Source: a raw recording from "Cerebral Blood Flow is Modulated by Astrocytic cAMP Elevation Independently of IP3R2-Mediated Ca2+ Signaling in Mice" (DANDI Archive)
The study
The authors ask whether raising cAMP in mouse cortical astrocytes changes vessel diameter, and whether this needs calcium release through IP3R2. Astrocytes express bPAC, a bacterial enzyme that makes cAMP under blue light, delivered by AAV.

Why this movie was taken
It is one of many light-pulse recordings, collected for comparison with control mice and IP3R2 knockouts; it was not chosen for what it shows. A 12-week female under ketamine-xylazine, somatosensory cortex from above, one-photon macroscope. The metadata list an Itpr2 mutant strain; whether this animal is a knockout is not stated. Albumin-mScarlet labels blood plasma; neither cAMP nor calcium is imaged. Left: fluorescence. Right: smoothed change from the first 18 s (grey none, white brighter, black dimmer, ±5%). Bright lines along both walls mean widening, dark lines narrowing, one of each movement. Blue light is on from 18.9 to 19.9 s; dimming of all vessels during the pulse is light leak. 150 frames, 0.8 s apart, each averaging 4 raw frames; 0 to 119.2 s. Sideways shifts were corrected and broad brightness changes divided out, so overall brightness is not absolute. Scale not recorded.

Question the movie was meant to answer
Do surface vessels change in width or brightness after the blue-light pulse, and if so which, when and in what direction?

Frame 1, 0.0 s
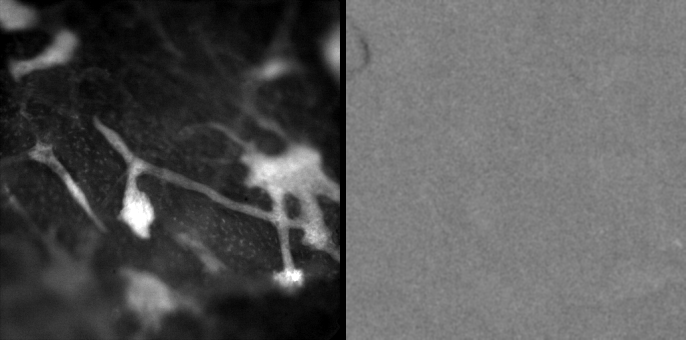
The cortical surface is at rest here, before any astrocyte has been driven by light. Circulating albumin-mScarlet fills the vessel lumens, so the bright tubes are columns of plasma rather than vessel walls. A branching vessel crosses the middle of the field and joins a stem descending from a broad bright region. Some of the irregular bright patches may be wide veins, out-of-focus vessels or pooled label; dye alone cannot separate arteries from veins.

In arteries and arterioles, contractile smooth muscle sets diameter, while veins are thinner-walled and more passive. Astrocytes, unlabelled here, cover vessels within the cortex with endfeet and form the glia limitans beneath the pial vessels. They can release potassium, lipid mediators and other vasoactive signals. Blue light will make bPAC raise cAMP inside them, testing whether this alone changes vessel tone and whether it needs calcium release through IP3R2. Because this animal's genotype is unstated, this recording cannot settle the second point.

For now, the vessels hold close to their baseline calibre: the change map is almost uniformly grey, without paired lines along the central branches. A dark arc at the upper-left edge follows a single narrow curve while its neighbours are unchanged, so it is probably a fine vessel holding less plasma than its own average, rather than tissue movement.

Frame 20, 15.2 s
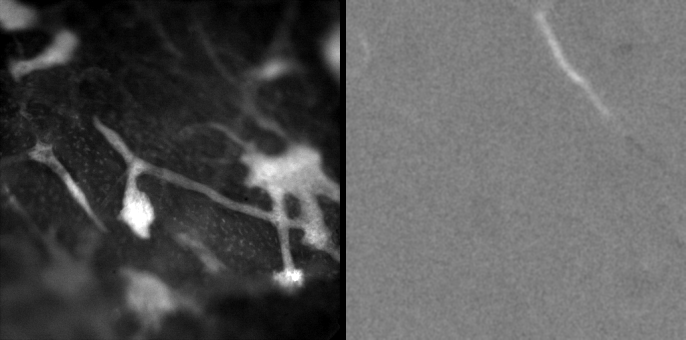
A slender vessel running toward the broad bright region is changing its plasma content spontaneously, before any blue light, so astrocytic bPAC cannot be the cause. It brightens faintly at 4.8-5.6 s, dims from 6.4 to 8.0 s and again at 10.4 s, returns to baseline by 12.8 s, then brightens strongly along its length by 15.2 s, when it also becomes visible in the fluorescence. Other fine vessels do the same on their own schedules: a neighbour brightens briefly at 2.4 s and weakly at 10.4 s, a hairpin-shaped one brightens at 6.4 s just as the slender vessel dims, and the upper-left arc switches from dark to faintly bright.

The signal is one line rather than a pair along the walls. Probably the mix of plasma and red cells is shifting: red cells exclude labelled albumin, so a plasma-rich stretch brightens and a packed one dims, as in slow or intermittent flow. A small diameter change in so thin a vessel could look similar.

The larger central branches hold their width. Later brightening of these fine vessels therefore needs caution.

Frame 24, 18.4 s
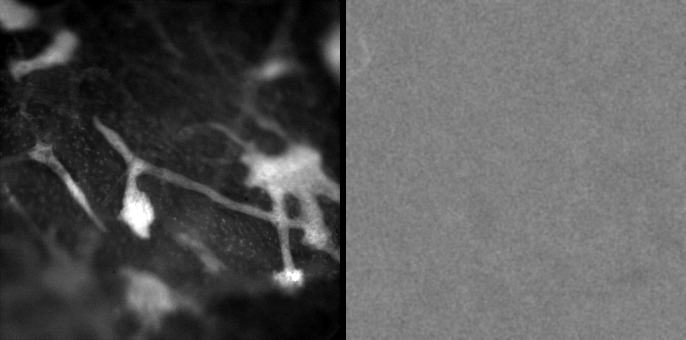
The slender vessel clears its plasma-rich stretch before the blue light, and the way it clears favours moving contents over a change in calibre. At 16.0 s the signal weakens at the end far from the broad bright region and strengthens from the bend toward it. By 16.8 s only the nearer stretch remains bright, and at 17.6 s the vessel is slightly dimmer than baseline before matching it at 18.4 s. A wall relaxing and recovering in place would be less likely to shift along the vessel like this.

Probably a plug of plasma with few red cells is being carried toward the bright region, with more red-cell-rich blood behind it. That direction would fit a small vein draining into a larger one, though dye alone does not prove it.

The central branches show no paired wall lines, so the vessels enter the pulse near baseline width. Their contents are already fading, however: the pouch below the central branch, the broad region and the foot of its stem have dimmed slowly and steadily since the start, the pouch by about 0.4%. A fall this steady, begun before any light, must be continued forward as the baseline when judging what follows.

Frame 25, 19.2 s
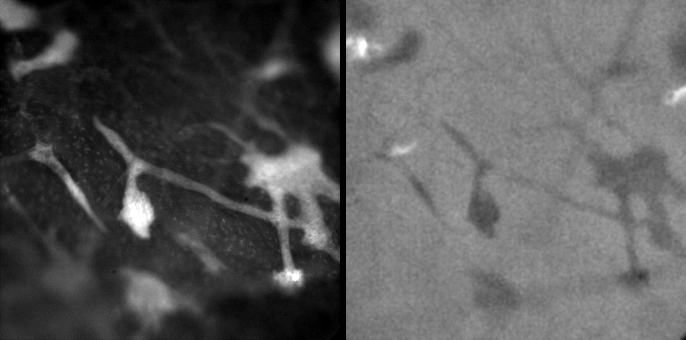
The blue pulse is now on, so astrocytes carrying bPAC should be starting to convert ATP into cAMP, though nothing here reports it. The vessels themselves show no response yet: their outlines match those at 18.4 s, and the change map shows whole lumens dimming together, from the central branches to the broad bright region, without paired wall lines. Stray blue light explains this, since it adds background and lowers the vessels' relative contrast; plasma loss or constriction in every vessel within one frame would be implausible.

The compact bright patches at the upper left, beside the left-hand vessel and at the right edge do not follow the vessel walls. They are probably scattered blue light or tissue fluorescing under it, and would then vanish with the pulse.

In other cells, bPAC builds cAMP over seconds and stays active for some seconds after light. Any astrocyte-to-smooth-muscle effect should therefore be judged once the light is off.

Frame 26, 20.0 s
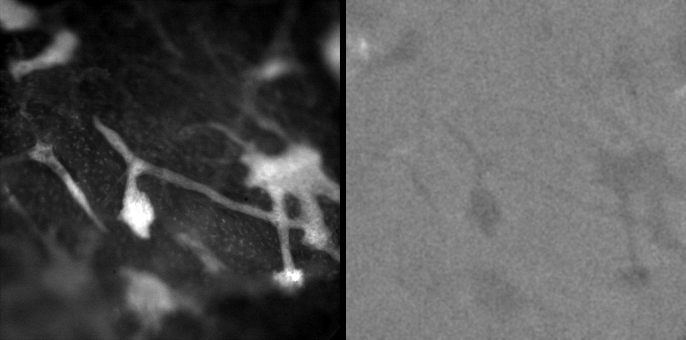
The vessels return most of the way to baseline as the blue light goes off, with no sign yet that astrocytic cAMP has changed their tone. The whole-lumen dimming has faded to a trace in the central branches, the left-hand vessel and the broad bright region, and the bright patches have weakened with it: the one beside the left-hand vessel is almost gone, while those at the upper left and right edge are faint. This shared, rapid fading supports light leak, since constricted vessels would be unlikely to recover everywhere within one frame and in step with patches outside their walls.

The remaining trace keeps the same pattern, so this averaged frame probably still includes the last fraction of the pulse. No paired lines flank the central branches, so their width is unchanged. Astrocytes may still be accumulating cAMP, and any signal to smooth muscle would need more time to move a wall.

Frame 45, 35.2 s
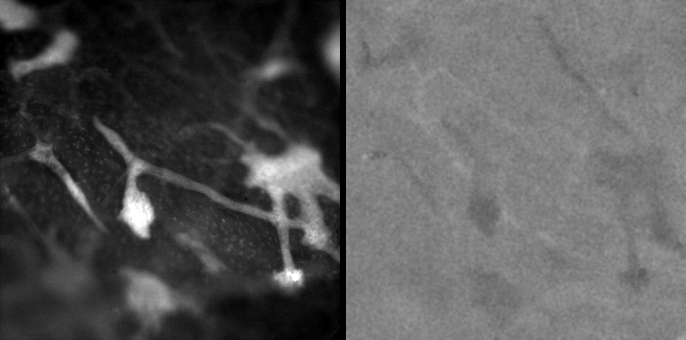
The larger vessels keep their calibre in the 15 s after the pulse, so any astrocytic cAMP rise has not visibly relaxed or constricted them. The central branches and left-hand vessel stay within about 0.3% of their starting width, and no paired lines follow their walls. The pouch, broad bright region and other wide lumens go on dimming at the rate they had before the light (about 0.02% per second in the pouch), so this is a continuing drift and not a second effect of the pulse. Bleaching of label that flow renews slowly is the likeliest cause; albumin tags that resist bleaching are recommended for slow-moving fluids [PMC12698288].

The slender vessel brightens weakly at 20.8-21.6 s, darkens from 23.2 s with its trough at 24.0 s, nearly recovers by 27.2 s, darkens again at 30.4 s and fades by 35.2 s. Red-cell-rich blood probably alternates with plasma, as before the pulse.

At the 24.0 s trough an arched fine vessel at the corner of the broad region brightens, and at 24.8 s other fine loops and blurred patches at the lower left brighten too. Probably plasma is briefly redistributed through several small vessels. It comes about 4 s after the light, but one such episode cannot be tied to it. The hairpin vessel and a fine vessel beside it also begin to look faintly brighter, by 0.2-0.3%.

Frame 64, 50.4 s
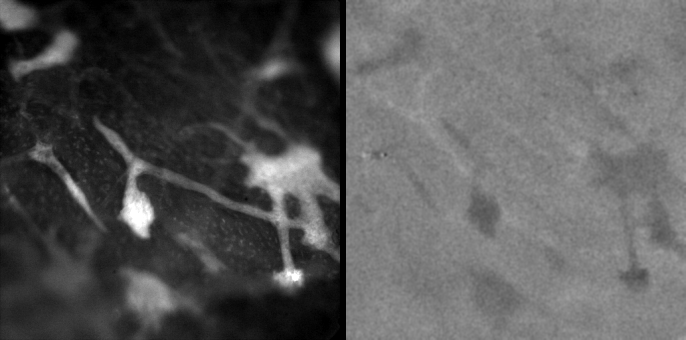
The larger vessels still show no change in calibre about 30 s after the pulse, so if astrocytes raised cAMP, it has not moved these walls: fitted widths of the central branches, stem, left-hand and upper-left vessels stay within about 0.3%. The dimming continues at its earlier steady rate and fills whole lumens: the broad bright region, its descending stem, the pouch and the upper-left vessel. Narrowing would darken mainly the edges. The branch linking pouch and stem does not dim but grows about 1% brighter, so plasma dye is not falling everywhere. Probably that branch is refreshed by flow while label elsewhere is renewed more slowly and bleaches.

The upper central limb darkens along its length, with a faint bright line on one side only. The limb itself does not shift, so the bright line is a separate fine vessel, one limb of the hairpin, running beside it. The left-hand vessel's dark line simply deepens with the general drift at unchanged width, so it is not constriction.

The slender vessel darkens at 36.0 s, returns near baseline from 36.8 s and then makes only small swings, faintly dark at 41.6 and 49.6 s. At 41.6 s the hairpin brightens briefly. Its general level has risen by 0.3-0.4% since the pulse, but gradually, with an onset too slow to place before or after the light.

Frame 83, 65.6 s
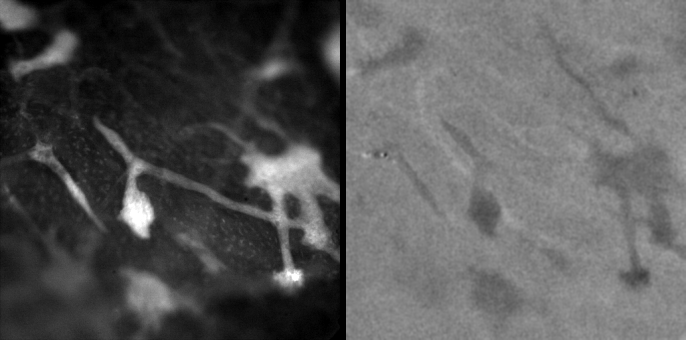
Blood content shifts across several fine vessels together at 56.0-57.6 s, while the larger vessels hold their calibre some 45 s after the pulse. The slender vessel darkens from 55.2 s, is darkest at 56.0-56.8 s, dips again at 60.0 s and fades only partly by 65.6 s. At its first trough the hairpin and an arched vessel beside the broad region brighten, the far tip of the left-hand vessel darkens and a darker band crosses the broad region's upper margin. Blurred patches at the lower left peak a frame later, at 57.6 s, when the arched vessel has mostly faded. The hairpin brightens once more, alone, at 60.8 s and is near its earlier level by 62.4 s.

The arched vessel and lower-left patches brightened in the same order at 24.0-24.8 s, again as the slender vessel darkened. Opposite signs, this order, and the unchanged sharpness, position and width of the larger vessels argue against a focus shift. Probably red cells and plasma are redistributed through connected small vessels, packing some while plasma fills others; local calibre changes remain possible.

The whole-lumen dimming continues at its steady rate, and the left-hand vessel's dark line follows it without pulsing, apart from the tip. Astrocytic cAMP, if raised, still has no recognisable effect on tone.

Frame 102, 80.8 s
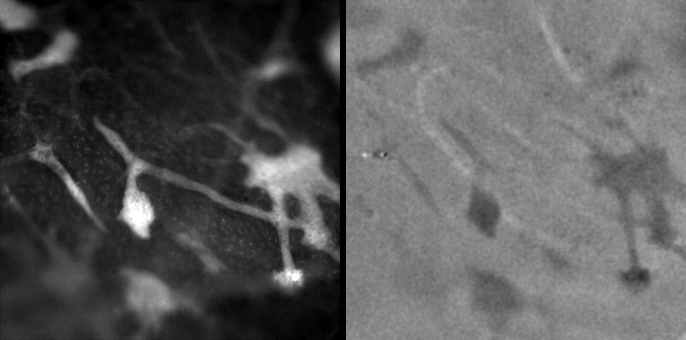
The slender vessel passes from red-cell-rich to plasma-rich contents again, and this time the refilling is caught partway. Its dark line is gone by 68.0 s, it darkens again weakly at 72.0 s, and most of its length stays near baseline until 80.0 s. The dark piece left beside the broad bright region lies in a wider branch that has been fading slowly with the other wide lumens, so it is not a last remnant of packed red cells. At 80.8 s a strong single bright line fills only the far stretch and ends abruptly at the bend. Probably a plasma plug is entering from the far end, supporting the earlier inferred flow toward the bright region; a local widening is less likely to stop so sharply, but one frame cannot prove movement.

The hairpin vessel varies only slightly, a little brighter at 73.6 and 80.8 s. Red cells probably remain unevenly distributed.

The wide lumens keep dimming at the same steady rate without paired wall lines, and the fitted widths of the central branches and left-hand vessel are unchanged. About 60 s after light, therefore, astrocytic cAMP still has no recognisable effect on calibre, and the plasma swings resemble those before the pulse.

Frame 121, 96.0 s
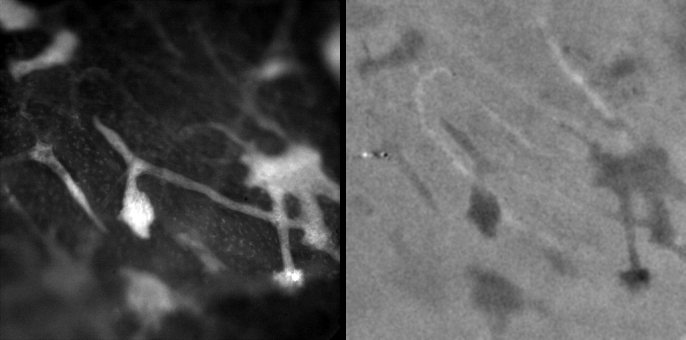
The slender vessel now carries a run of plasma-rich stretches toward the broad bright region. The front that stopped at the bend at 80.8 s lies beyond it by 83.2 s, with the far end behind it already fading, and the whole length is bright at 85.6-87.2 s. From 88.0 to 90.4 s the far stretch stays bright while the part beyond the bend is dark, with the boundary fixed at the bend; at 91.2 s that nearer part fills abruptly as the far end fades. A weaker line remains at 96.0 s. Two similar displacements strengthen the case for moving contents, probably plasma gaps between packed red cells, over relaxation of the wall. A boundary resting at the bend for over 2 s suggests that flow paused there, or that a side branch joins at the bend and delivers red cells. Flow between sampled moments could still hide reversals.

Plasma-rich phases now dominate where red-cell-rich ones did earlier, so that earlier darkening was not a lasting response to light. The hairpin vessel stays weakly bright, varying slightly.

The wide lumens keep their steady dimming, without paired wall lines or a change in fitted width. About 76 s after the pulse, astrocytic cAMP still has no recognisable effect on calibre.

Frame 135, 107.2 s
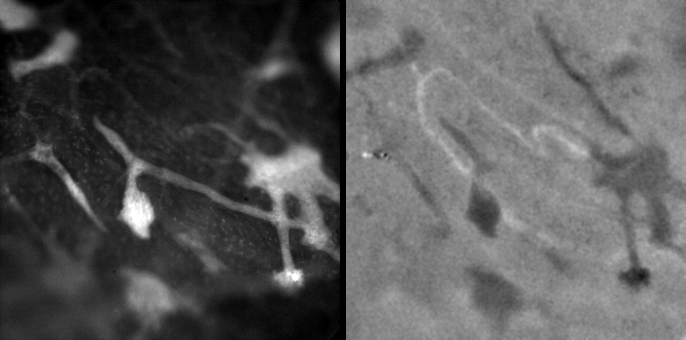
Red-cell-rich blood replaces plasma in the slender vessel after two more plasma plugs have passed. It clears almost to baseline at 98.4 s; a bright stretch then enters the far part at 100.0 s, reaches toward the broad region at 101.6 s and is strongest beyond the bend at 102.4 s as the far end fades. A second, shorter plug follows at 104.0 s and survives only in the nearer part at 104.8 s. Darkening then enters from the far end at 106.4 s and fills the length at 107.2 s. Bright and dark contents advancing the same way fit moving blood better than wall relaxation.

The hairpin is brightest at 104.0-104.8 s. At 107.2 s the arched vessel by the broad region brightens strongly, the outer end of the upper-left vessel and the tip of the left-hand vessel darken, and a darker band crosses the broad region's upper margin. The same group changed with the same signs at 56.0-56.8 s, so this is a recurring pattern. Probably plasma and red cells are redistributed through connected small vessels, the band being a stream of red cells. The larger vessels stay as sharp and as wide as before, which makes a focus change unlikely.

No paired wall lines appear about 87 s after light, so no astrocyte-driven change in tone is recognisable.

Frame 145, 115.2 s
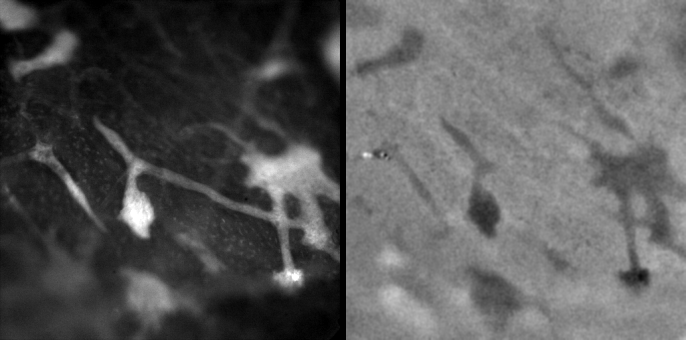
The fine vessels lose the contrasting fillings seen at 107.2 s within about two seconds, as expected if red cells and plasma are simply passing through. The arched branch has lost its brightness by 108.8 s, and the hairpin fades to a trace, returns weakly at 111.2 s and is near its earlier level by 112.8 s. The darker band inside the broad bright region also disappears, so if it was a red-cell stream it was brief. The tip of the left-hand vessel and the outer end of the upper-left vessel stay dark for several seconds longer.

The slender vessel is back near baseline by 109.6 s, then darkens again from 111.2 s, first in its far part, and fades gradually by 115.2 s. Red-cell-rich blood probably enters from the far end again. The dark piece beside the broad region is a wider branch that has faded slowly with the other wide lumens, so it says nothing about the direction of flow.

Blurred patches at the lower left brighten as the arched branch fades, peak at 108.8-109.6 s, weaken, and peak again at 115.2 s. The sharp vessels do not change width, position or sharpness with them, so deeper vessels filling with plasma are likelier than a focus change. About 95 s after the pulse, the wide lumens keep their steady dimming without paired wall lines, so astrocytic cAMP still has no recognisable effect on calibre.

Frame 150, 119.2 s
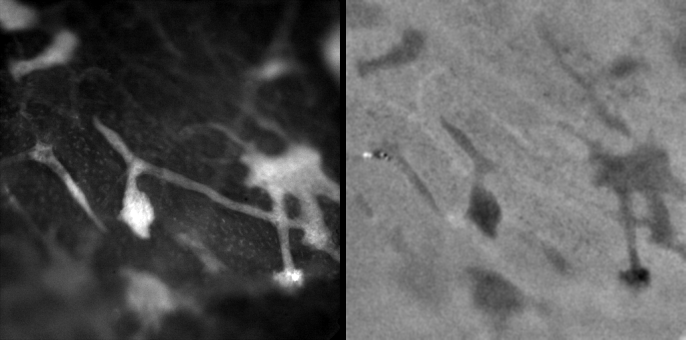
The larger vessels end the recording, about 99 s after the pulse, at the width they had before it: the central branches, stem, left-hand and upper-left vessels are all within about 0.4%, without paired wall lines, so the calibre change that astrocytic cAMP might have driven is not recognisable. The left-hand vessel keeps its single dark line, about 4% dimmer at unchanged width. Its fading ran steadily from before the light, so narrowing is unlikely.

The slender vessel still alternates: its dark line weakens at 116.0 s, stays faint to 117.6 s, then darkens slightly along its length at 118.4 s, probably as red-cell-rich blood returns. The hairpin is faintly bright again by 119.2 s. Swings like these preceded the light, so they are not evidence of a response to it.

The blurred lower-left patches fade toward their earlier level, probably as the plasma-rich blood in deeper vessels passes on.

Without cAMP measurement or a stated genotype, the absence of a response could reflect weak bPAC activation, missing IP3R2, poorly contractile veins, or changes too small to resolve.

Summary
Smooth muscle sets the calibre of arteries and arterioles, and astrocytes can influence its tone. Here blue light should make bPAC raise astrocytic cAMP, while plasma albumin-mScarlet shows the vessel lumens. Before light, the larger vessels held their width while their wide lumens already dimmed slowly. A slender vessel leading to the broad bright region swung between dim (7.2 and 10.4 s) and bright (15.2 s). At 16.0-17.6 s its bright stretch shifted toward that region and cleared, probably as plasma-rich blood passed between packed red cells.

During the pulse (19.2 s) all lumens dimmed from light leak, recovering by 20.8 s. The slow dimming then continued at its earlier rate to 119.2 s, without paired wall lines. The slender vessel kept alternating: dark at 24.0 and 56.0-56.8 s, mostly bright at 80.8-104.0 s, dark at 107.2 s. Other fine vessels changed with it in three brief episodes. Astrocytic cAMP, if raised, produced no recognisable calibre change.

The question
Width: no measurable larger vessel changes. The central branches, stem, left-hand and upper-left vessels stay within about 0.4% of their starting width to the end, and the left-hand vessel's dark line is fading, not narrowing. The same measurement finds widening of up to about 9% in a vessel of another bPAC mouse, so it could have shown a clear response. A second field from this mouse shows faint paired bright lines within about 5 s of its pulse, so this null result may not hold for all its vessels. Widths can also drift by several per cent in control mice.

Brightness: the dimming at 19.2 s is light leak. The slow dimming starts before the pulse and does not change pace with it, so it is not a response. The slender vessel changes in both directions, as before light. The hairpin also brightened before light (6.4 s), but its general level rises by 0.3-0.4% from about the pulse to 45 s and stays up; this onset is too gradual to assign to the light. One recording without cAMP readout or stated genotype cannot test IP3R2.

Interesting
First, plasma-rich stretches advance along the slender vessel toward the broad region at 15.2-16.8, 80.8-83.2, 100.0-102.4 and 104.0-104.8 s, and a boundary rests at its bend from 88.0 to 90.4 s. This could reflect intermittent flow into a vein, with a pause or a joining branch at the bend. I am fairly confident that contents move and moderately confident of the direction. Labelled red cells and fast line scans would test it.

Second, at 24.0, 56.0-56.8 and 107.2 s the slender vessel darkens while an arched fine vessel brightens, and blurred lower-left patches follow about 1-2 s later. Sharpness, width and position of the larger vessels do not change then, so focus is unlikely. A shared, spontaneous shift in how red cells and plasma divide among small vessels is my guess, with moderate confidence in the recurrence and low confidence in the cause. Breathing and heart-rate records with simultaneous flow imaging would help.

Third, the pouch, broad region and stem fade steadily while the branch linking pouch and stem brightens by 1-2%. In the other recordings, controls included, small bright specks fade steadily too, while large bright areas mostly change much less. Probably label that flow renews slowly bleaches, while flowing plasma is replaced. Confidence is moderate. Switching the excitation off for a minute and checking for recovery would test it.

